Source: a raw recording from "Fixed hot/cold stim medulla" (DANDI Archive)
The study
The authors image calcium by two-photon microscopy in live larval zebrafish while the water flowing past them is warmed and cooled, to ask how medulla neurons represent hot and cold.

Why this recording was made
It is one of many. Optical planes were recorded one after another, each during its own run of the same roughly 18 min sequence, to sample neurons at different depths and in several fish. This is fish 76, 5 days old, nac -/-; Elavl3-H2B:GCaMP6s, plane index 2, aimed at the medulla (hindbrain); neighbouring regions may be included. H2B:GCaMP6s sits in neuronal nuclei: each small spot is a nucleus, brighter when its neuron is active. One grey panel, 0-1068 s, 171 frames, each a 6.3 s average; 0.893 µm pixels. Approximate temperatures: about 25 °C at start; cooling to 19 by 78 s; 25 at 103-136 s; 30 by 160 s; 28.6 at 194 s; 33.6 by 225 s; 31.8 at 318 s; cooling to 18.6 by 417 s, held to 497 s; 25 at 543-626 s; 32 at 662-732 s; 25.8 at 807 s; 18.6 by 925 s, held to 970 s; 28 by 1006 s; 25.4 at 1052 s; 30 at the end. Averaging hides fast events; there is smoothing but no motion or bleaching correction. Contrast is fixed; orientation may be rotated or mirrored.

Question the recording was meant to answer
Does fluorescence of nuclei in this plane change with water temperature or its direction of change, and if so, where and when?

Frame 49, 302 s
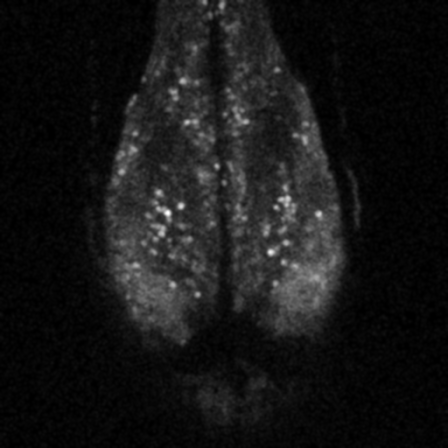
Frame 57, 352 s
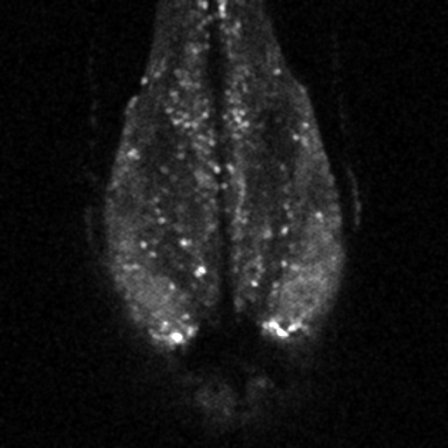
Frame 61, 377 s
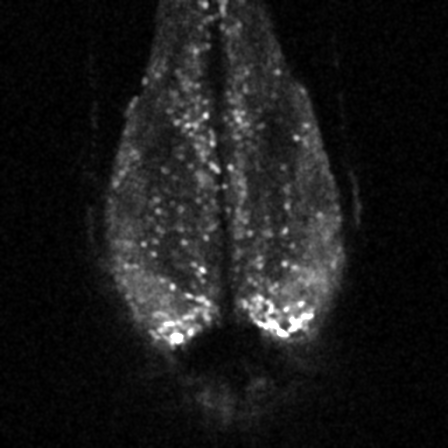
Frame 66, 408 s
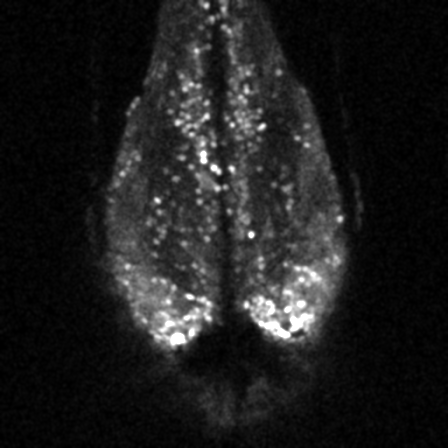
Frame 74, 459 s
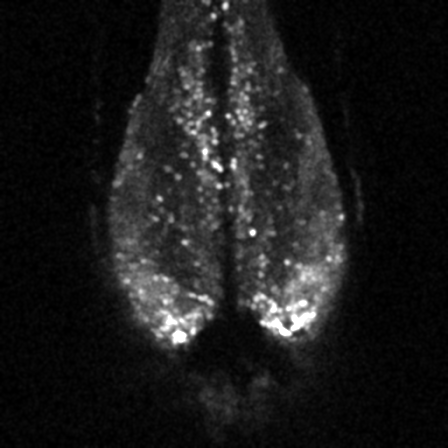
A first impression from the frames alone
Ordered outward recruitment from two foci that ignite together. Seen: the tips are quiet at 320 s, both are lit by 327-333 s, and further nuclei join at greater distance through about 408 s while the cores stay saturated. Onset is nearly synchronous on the two sides, then spread is slow on each. Inference: a common trigger (temperature, commissural or arousal input) may start both, followed by local recruitment through synapses, gap junctions, extracellular potassium or a neuromodulator. Unlike classical spreading depression, no dark wake follows the front, although saturation could hide changes. Graded thermal thresholds are the main alternative.

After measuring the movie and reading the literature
Paired hindbrain ignition, cause unsettled, one fish
As one larval zebrafish began to be cooled after a long warm spell, two mirror-image clusters of hindbrain neurons lit up and grew in step on both sides; because the same fish showed whole-field calcium surges in two other recordings, the clusters may belong to an abnormal seizure-like state, but this link is not tested and an ordinary history-dependent cooling response remains possible.

The tests that would settle the cause are missing: simultaneous volume imaging, field potentials, and repeats in other fish. What follows concerns one animal.

Seen: both rostromedial hindbrain tips are dark to frame 52, light in frame 53 as cooling from a long warm spell begins, and stay bright for about 200 s. Motion at ignition is about half a pixel. Paired tips occur in 2 of 6 movies, both fish 76.

Ordered outward growth is only partly borne out. Onset rises with distance on 3 of 4 sides, but on 1 of 4 after removing nuclei that also answer ordinary cold. Much of the apparent spread is cold-activated cells joining as the water cools. The two sides gain area in the same frames in 2 of 2 movies (r 0.86 and 0.90). This favours a shared driver over two independent local waves, but the shared cooling ramp was not regressed out.

A fixed temperature does not explain the tips: they ignite near 31 °C once, are silent at the second crossing, and partly relight at about 21-18 °C. That last response also shows they can act as ordinary cold-activated cells.

The other planes of the fish suggest an abnormal state. Plane 5 brightens across nearly its whole field at frame 54, the same stimulus phase as the tips; plane 7 does so twice, in heat. Responding pixels rise about 6-7.5 fold and stay high for over 100 s. Thus three sustained events occur in 2 of 4 planes of fish 76 and in 0 of 2 planes of other fish. But only 1 of 3 coincides in phase with the tips, and neither tip movie goes on to generalise. I put a confined seizure-like or spreading-depolarisation-like event at about 40%, and a history-dependent cooling response at about 35%.

Processing: averaging 15 raw frames, smoothing, gamma and fixed contrast cannot create a tissue-specific ignition absent from neighbours, but averaging hides fast bursts and makes wave speeds rough, clipping hides changes in bright cores, and one optical plane cannot separate lateral spread from a front rising from depth.

Nearest opened paper: PTZ seizures generalising front to back in zebrafish larvae. Heat-linked spreading depolarisation is known in mutant mice and locusts. A paper on brain dysfunction during warming in zebrafish larvae exists but could not be opened. The record mentions none of this. Left as possibly new: the paired, confined form in an undrugged larva. Practical point: check fish 76 before using its planes for thermal tuning.

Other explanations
A. Ordinary but history-dependent cooling or cold response of a rostral hindbrain population, with graded sensitivity. About 35%. For: at cooling onset in 2 of 2 tip movies; bilateral; tip nuclei also respond in the last cold period; many joining nuclei are ordinary cold cells. Against: almost silent in cooling 1 and at 732-807 s in the main movie (that ramp was slower, 0.08 versus 0.13 °C/s, after a shorter, milder hold, so not a clean test). Plane 3 relights weakly at frame 125.
B. Local recruitment from each focus (synapses, gap junctions, potassium, neuromodulator). About 12%. For: right-side order; zone shrinks back towards cores. Against: event-specific order in 1 of 4 sides; left-right gain locked at lag 0. Shared cooling inflates that lock, so B is disfavoured, not excluded. A front rising obliquely from depth would look alike in one plane.
C. Fixed absolute thermal thresholds. About 5%: same temperature crossed with and without ignition.
D. Motion, tilt or focus. About 3%: sub-pixel shift at ignition, 9x step in a single nucleus, surroundings in register.
Remainder: unknown.
Not exclusive: poor health, low oxygen, light damage. Plane 7 starts raised and falls from 22.4 to 19.0 in seven frames, consistent with an earlier event or plain onset adaptation.

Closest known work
Nearest paper opened: PMC6424556 (passages): PTZ seizures in larval zebrafish generalise to all regions from anterior to posterior. Same: generalised, rostral-first calcium activation. Differs: drug-induced, one to two brief events per minute, no thermal stimulus. What is left as new: undrugged larva, thermal sequence, surges above 100 s, and the confined paired tips.
PMC10445687 (opened in passages): a hyperthermic seizure raises spreading depolarisation frequency in Scn1a-deficient mice, about 2.2 mm/min; none in wild type. Differs: mutant mouse, electrodes.
PMC2137934 (opened in passages): hyperthermia gives all-or-none, spreading-depression-like potassium surges in locust, about 2 mm/min. Differs: insect, electrodes.
PMC5579280 (abstract only): chill coma in locust starts with spreading depolarisation.
PMC12158752 (opened in passages): zebrafish warming tolerance; no brain imaging in the passages read. It cites PMC9522358, 'Brain dysfunction during warming is linked to oxygen limitation in larval zebrafish', which is not in the open collection. From memory only, that paper reports brain-wide depolarisation near the upper thermal limit; it may pre-empt most of the novelty.

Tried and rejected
Motion or tilt: rejected as cause of ignition. Fixed threshold: rejected. Onset-distance test with focus nuclei: discarded as circular. 
MEASUREMENTS AGAINST MY READING: (1) The pixel-jump search picks out whole-field events (37-60% of tissue) but not the tips: main peaks at 2.1% and plane 3 tips at 1.1%, below ordinary warm responses in the same movie (1.3%, frames 103-106) and cold responses in fish 88 (4.0%) and 95 (5.6%). Tips were recognised by place and timing, not by that search. (2) 2 of 3 whole-field events precede cooling. (3) Tip nuclei relight in ordinary cold. (4) Plane 3 left tip already has 33 lit px at frame 51, before cooling begins, so ignition there is not sharply bilateral. (5) Fish 88 and 95 show brief mean-brightness spikes (near 540 s and 620 s), not examined, possibly movement; so brief global transients are not unique to fish 76, though sustained ones were seen only there.
NOT RUN: removal of the shared temperature drive from the left-right correlation; identical-location test in other fish; raw-rate timing.

